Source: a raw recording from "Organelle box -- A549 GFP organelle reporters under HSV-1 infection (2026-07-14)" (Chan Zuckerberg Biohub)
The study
Live A549 human lung adenocarcinoma cells, each well carrying one GFP-tagged organelle marker, are left uninfected or infected with mCherry-tagged herpes simplex virus 1 (HSV-1) at MOI 3 and imaged on a spinning-disk confocal every 3 h.

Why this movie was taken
It is one field of many in a collection that records organelle reporters with and without infection; nobody chose it for what it shows. It comes from infected well D4; other fields with this marker include uninfected controls (wells A4, B4). Top left: GFP-MAP1LC3B, a marker for autophagosomes, as a maximum projection that may not span the cells' whole depth. Top right: label-free phase, one plane. Bottom left: the virus's mCherry, which fills infected cells, one plane. Bottom right: Hoechst (DNA), one plane. Six frames, at 0, 3, 6, 9, 12 and 15 h after virus was added; 0.351 µm per pixel. Fluorescence is shown at fixed contrast with gamma 0.7, and the brightest parts can saturate. Bleaching, drift and focus are not corrected. Cells can move, divide or detach unseen between frames.

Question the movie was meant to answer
Do the GFP-MAP1LC3B signal, cell shape, viral mCherry and Hoechst-stained nuclei change over 15 h after virus is added, and if so when and in which cells?

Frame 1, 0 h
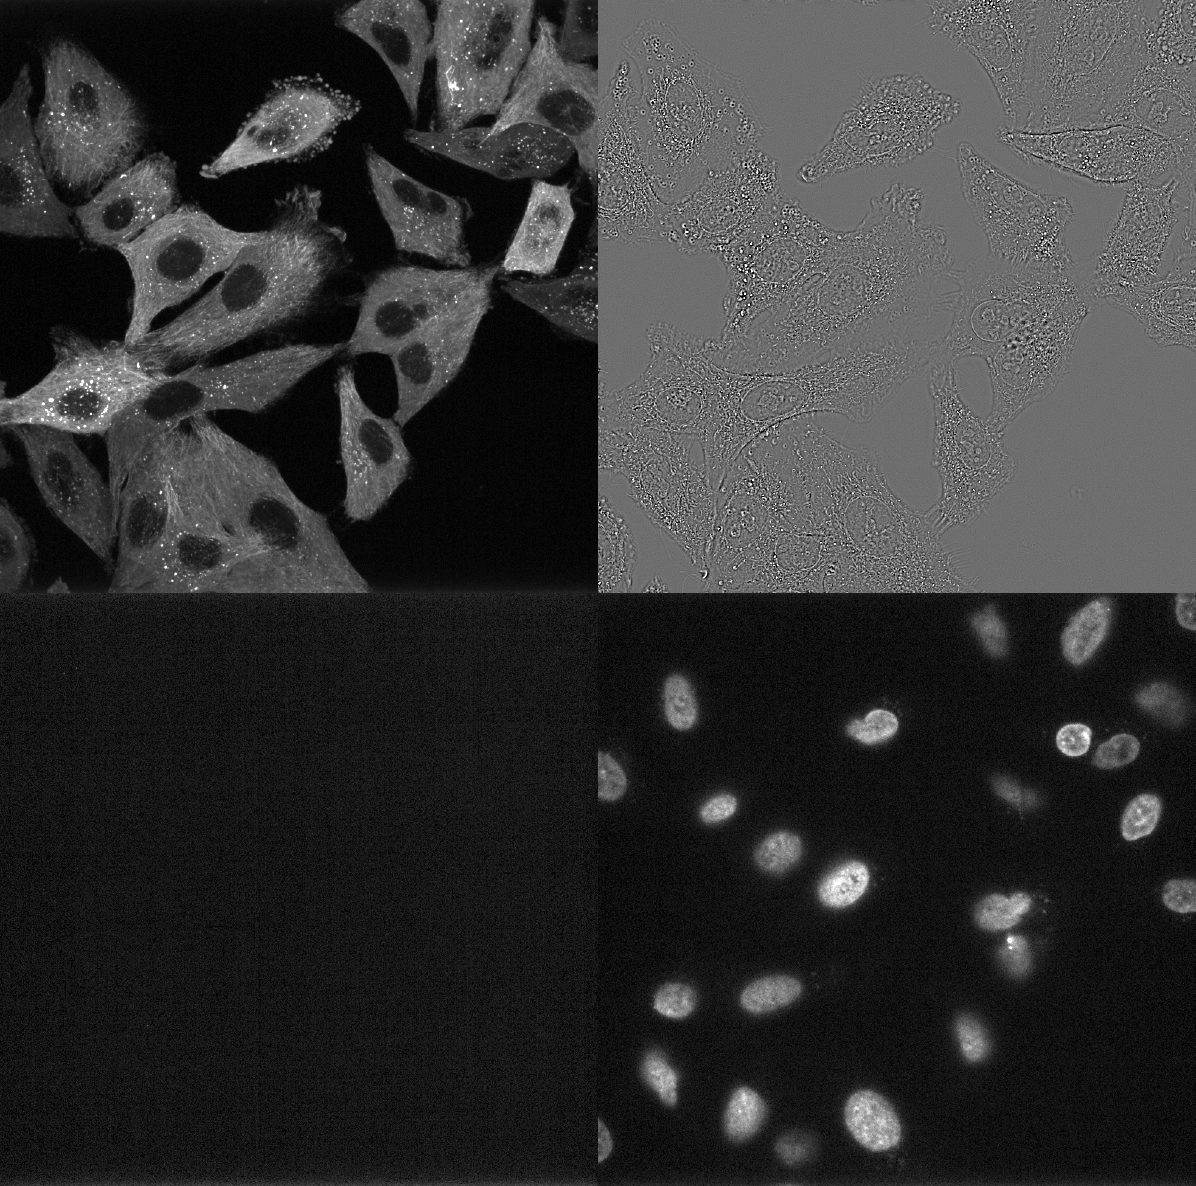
These A549 lung epithelial cells are running autophagy at a baseline level that differs from cell to cell, and none yet shows viral gene expression. LC3B is made as a soluble cytosolic protein. When autophagy starts, it is conjugated to phosphatidylethanolamine on growing autophagosome membranes, turning diffuse GFP into puncta; after fusion with lysosomes, acid quenches GFP and proteases degrade the cargo. Puncta therefore reflect the balance of formation and clearance, not flux itself.

Here most GFP-MAP1LC3B is diffuse, with fine fibres along the cell axes that probably reflect its known association with microtubules. Nuclei are comparatively dark. Some cells carry many perinuclear puncta while neighbours have few, so each cell is best compared with itself later.

The cells are flat and spread, with tapering ends and fringed edges. Hoechst shows mostly oval nuclei with textured chromatin; a few are lobed or indented, a pre-existing variation rather than a viral effect.

The mCherry channel is at background, as expected before incoming genomes have been expressed. In other work, HSV-1 stress signalling promotes autophagy while viral ICP34.5 and US11 restrain it. The coming frames test whether puncta, shape or chromatin change as mCherry appears.

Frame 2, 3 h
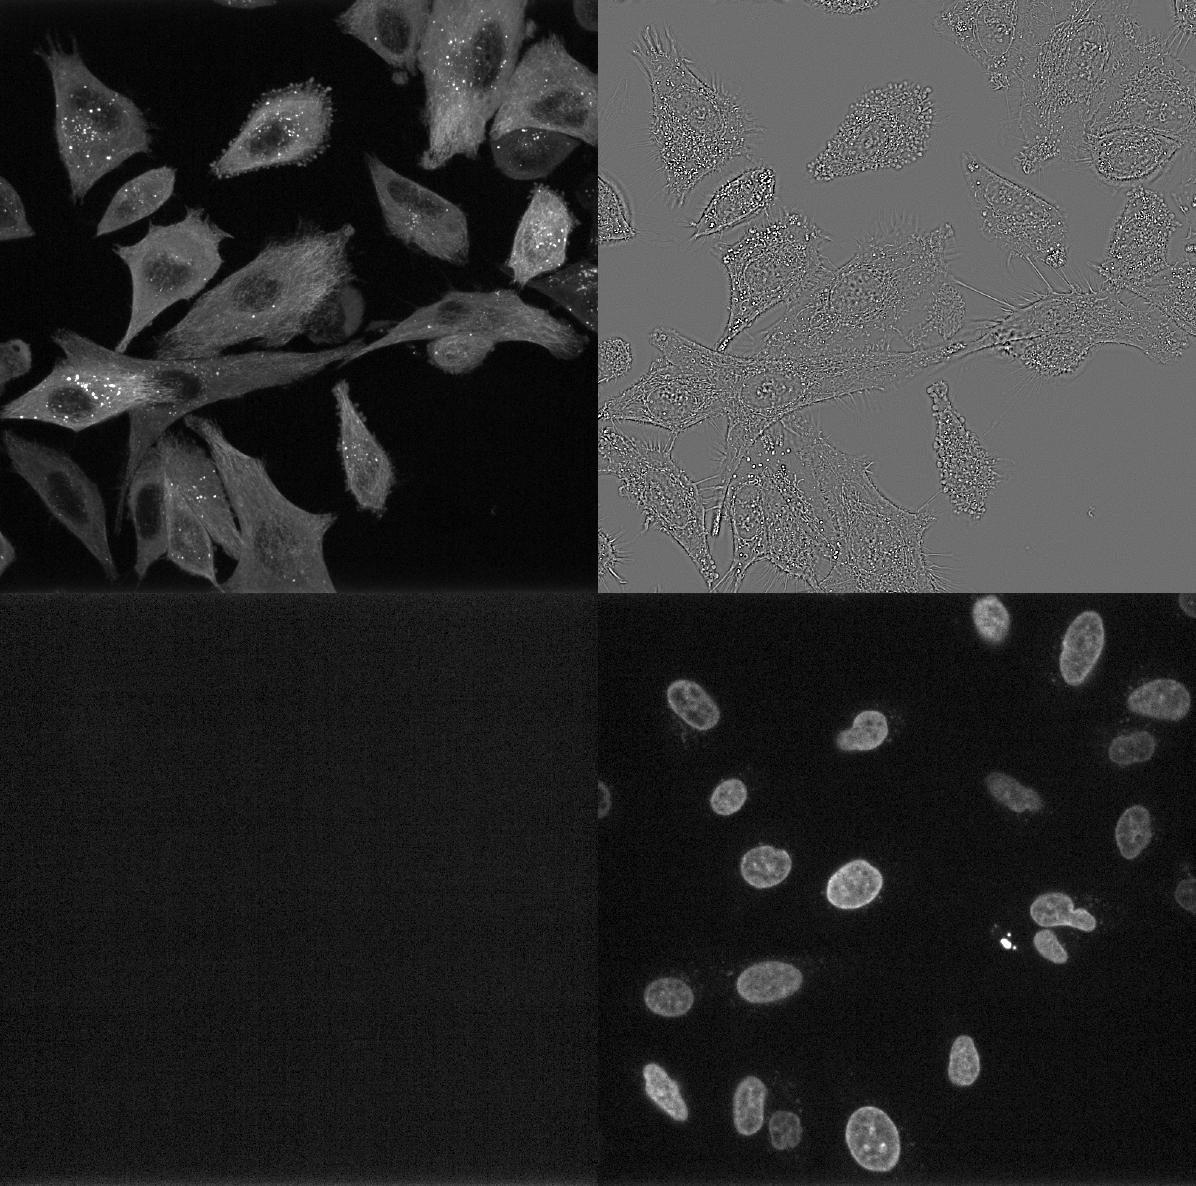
The cells are remodelling their adhesions and drawing in their edges before clear viral mCherry appears; at most a trace lies over the upper-left cell, close to the detection limit. The broad sheet at the bottom has separated into narrower cells with gaps between them, and phase shows fine spikes along many margins, probably retraction fibres still anchored to the substrate. Cell cover falls from about 57% to 46% of the field. Cells in three uninfected fields instead spread over the same interval, so ordinary migration is an unlikely cause. HSV-1 entry can alter actin signalling, but differences in inoculum or handling between wells are not excluded. A near-background reporter doesn't exclude entry or early transcription, because mCherry must accumulate and mature.

Autophagosomes show no clear shared response. The heavily punctate lower-left cell remains one of the richest but has fewer, now mostly on one side of its nucleus, perhaps by dynein-driven transport. The upper-left cell has fewer but more distinct puncta. Nuclei look less dark in GFP-MAP1LC3B, a shift absent from uninfected cells, perhaps because more cytoplasm lies over them as cells contract. Sharper Hoechst nuclei probably reflect focus; most remain oval, without clear virus-like chromatin rearrangement.

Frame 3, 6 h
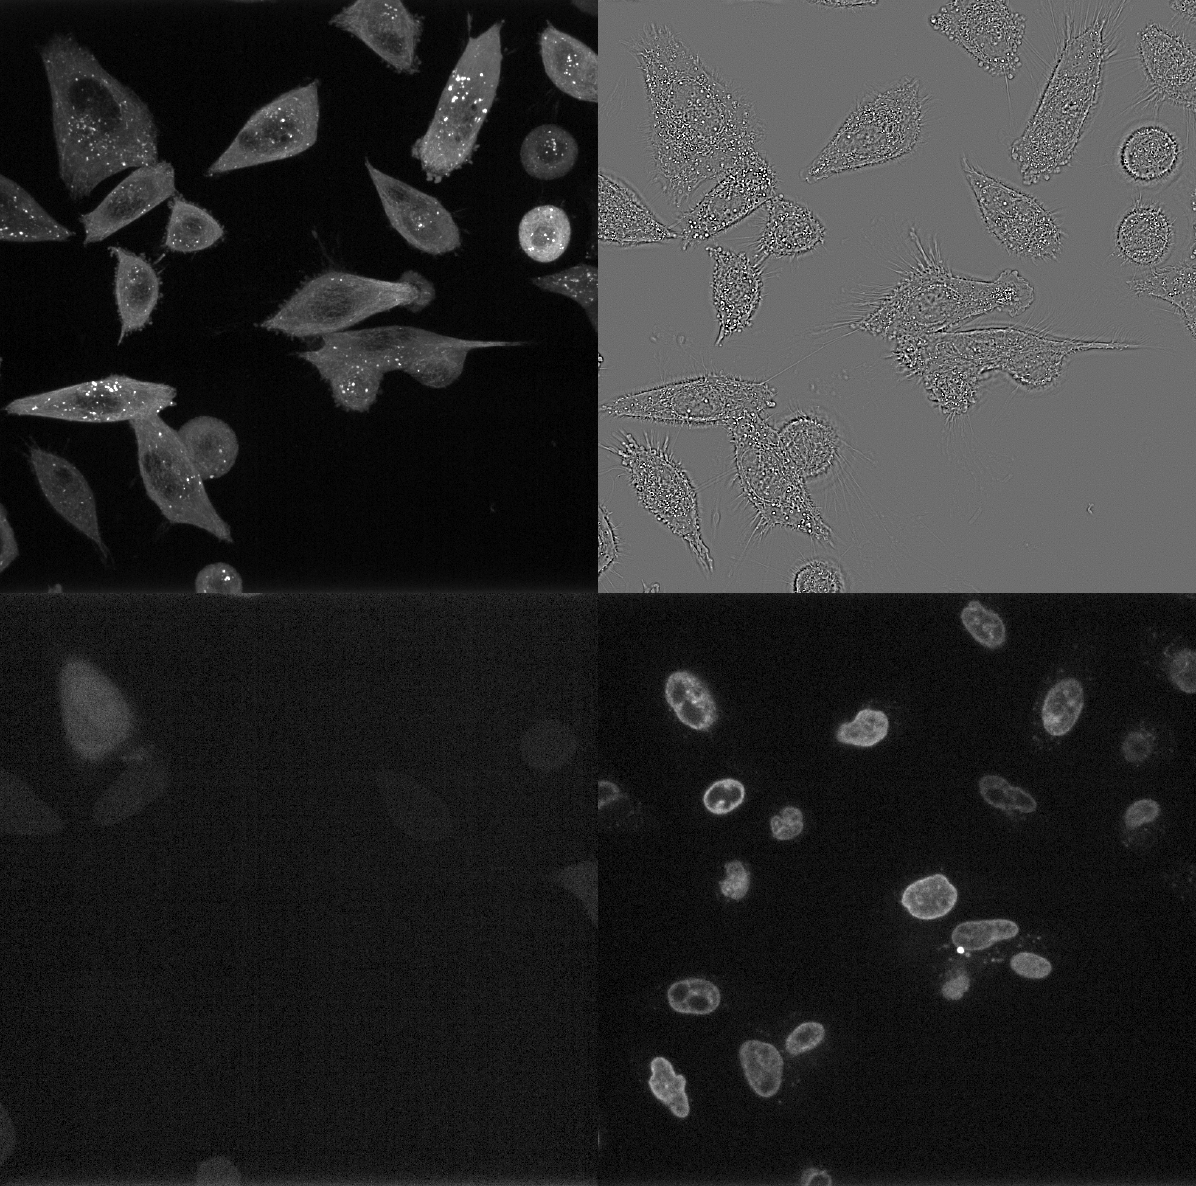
Viral gene expression has become detectable, but unevenly. The upper-left cell has clearly accumulated mCherry, while its smaller neighbour, the left-edge cell and a few others are only just above background. This spread probably reflects differences in genome dose and in the timing of entry or expression.

Chromatin is rearranging too: the upper-left nucleus and its neighbour's now have dark interior spaces and bright rims, consistent with replication compartments pushing host DNA outward, though enlarged nucleoli could look similar. The heavily punctate lower-left cell shows comparable voids with mCherry no more than a trace above background, so nuclear change can come before a clear reporter signal.

Contraction is at its fastest: cell cover falls from about 46% to 29% of the field, and several cells have rounded, with retraction fibres and less evident fibrous GFP-MAP1LC3B, suggesting adhesion and cytoskeletal remodelling. Uninfected cells stay spread, linking this to infection. Yet the strongest mCherry cell remains broadly spread, so contraction doesn't track reporter level. Autophagosomes have become more prominent in the contracted, mCherry-negative upper-right cell; the upper-left cell has many small, dispersed puncta. Increased formation, slower clearance or thicker cytoplasm could contribute.

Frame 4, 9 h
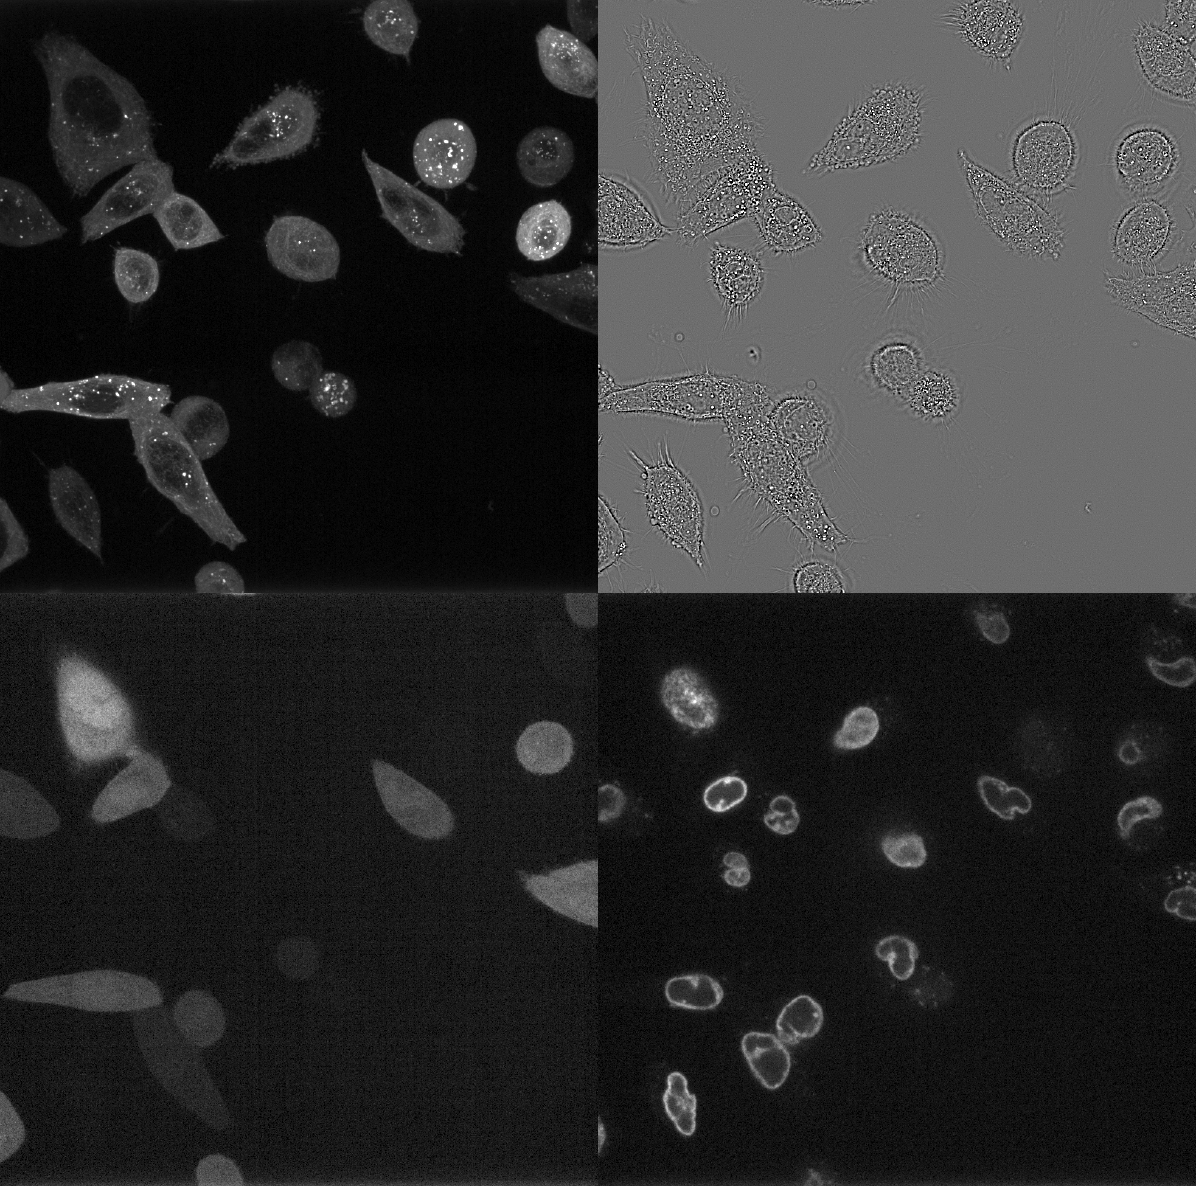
Viral expression has spread to more than half of the cells and risen in those already positive, as later-starting infections accumulate mCherry. The lower-left punctate cell, with barely a trace at 6 h, is now clearly positive, supporting the idea that its nuclear voids marked infection.

Many nuclei now have Hoechst confined to a thin, often indented rim, consistent with growing replication compartments displacing host chromatin; nuclei in uninfected fields stay filled. Some rimmed nuclei still lack clear mCherry, whereas two central nuclei without mCherry remain filled. The strongest mCherry cell instead has mottled chromatin, perhaps from a different optical plane.

That cell has lost about 30% of its cytoplasmic GFP-MAP1LC3B since 6 h and many puncta. Average signal in uninfected cells falls by under 10% over the same interval, so bleaching alone is an unlikely cause; host shutoff or autophagy inhibition could contribute. The lower-left cell keeps its puncta despite rising mCherry, so loss isn't uniform.

Cells in the central cluster have rounded and separated, suggesting weakened adhesion. The upper-right cell, with mCherry only at the detection threshold, has also rounded with large puncta, so neither change requires strong reporter expression.

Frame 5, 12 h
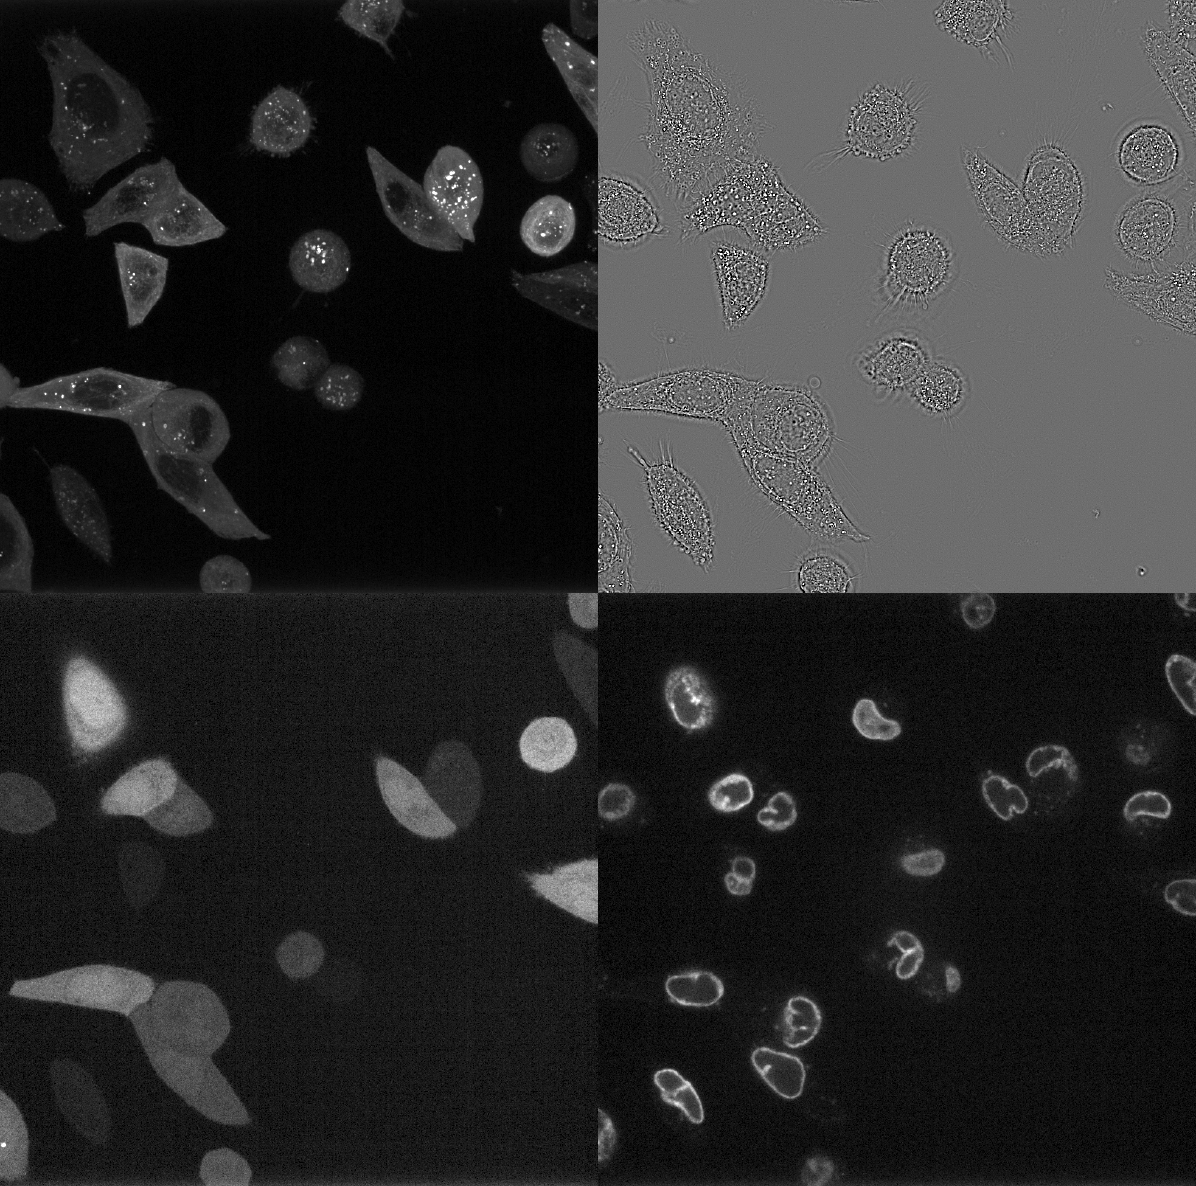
Infection is advancing at different times in different cells: early expressers keep accumulating mCherry while late ones cross the detection threshold. The lower-left spindle cell and the small cell below the upper-left group had rimmed or divided nuclei without clear reporter at 9 h; both are now faintly positive, strengthening the view that chromatin rearrangement can precede clear mCherry. The strongest upper-left cell now shows a dark nuclear interior with a rim and bright clumps, consistent with replication-compartment growth or a changed focal plane.

Rounding is reversible in some cells: the small cell has respread into a wedge, the mCherry-positive round cell beside the lower diagonal one has nearly doubled its spread area, and the upper-right punctate cell has elongated against its neighbour, now with weak mCherry. The central pair stays rounded, and the reporter-negative spiky cell near the top now rounds, so adhesion is changing in both directions.

Autophagosomes still diverge. The lower diagonal cell loses most puncta as mCherry rises, fitting viral restraint or faster clearance, whereas the upper-right cell keeps large ones. The central reporter-negative cell, its nucleus still filled, rounds further and gains clustered bright puncta, perhaps from stress or early infection.

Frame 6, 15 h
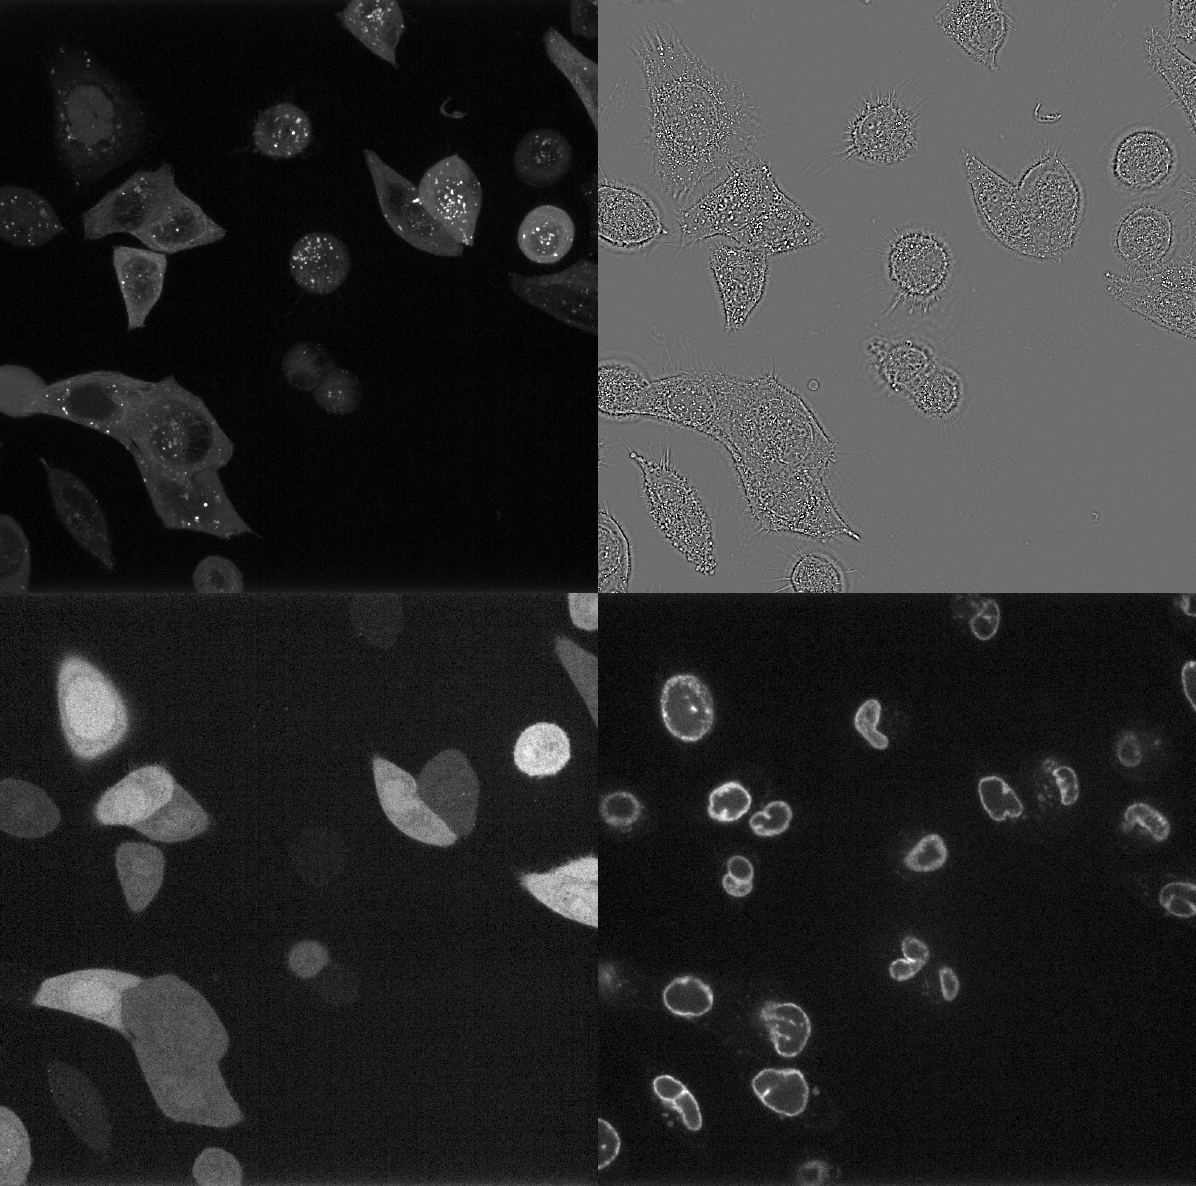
Infection now registers in most cells in view, and a late starter repeats changes seen in early ones. The central cell, reporter-negative at 12 h with a filled nucleus, now has Hoechst in a rim around a dark interior and barely detectable mCherry, favouring early infection over unrelated stress. The wedge-shaped cell's mCherry has risen clearly, and the top-edge cell is now plainly, though faintly, positive. Three conspicuous cells remain negative: the round, spiky one near the top, the GFP-bright round one near the right edge, and a round, puncta-poor one at the left edge.

The upper-left cell has lost much of its remaining cytoplasmic GFP-MAP1LC3B while its nuclear signal has risen about threefold, reversing the 12 h pattern. Selective cytoplasmic loss cannot explain that rise; LC3B probably entered the nucleus or became trapped there. The cell retains its mCherry, so general leakage is unlikely.

Puncta persist in the upper-right cell and spread out in the central one. The lower-left cell loses most of its puncta as mCherry climbs, and the lower diagonal cell keeps only a few. Its round neighbour flattens further and gains puncta, so loss isn't universal. One cell of the central pair blebs, possibly injured; no widespread lysis is visible.

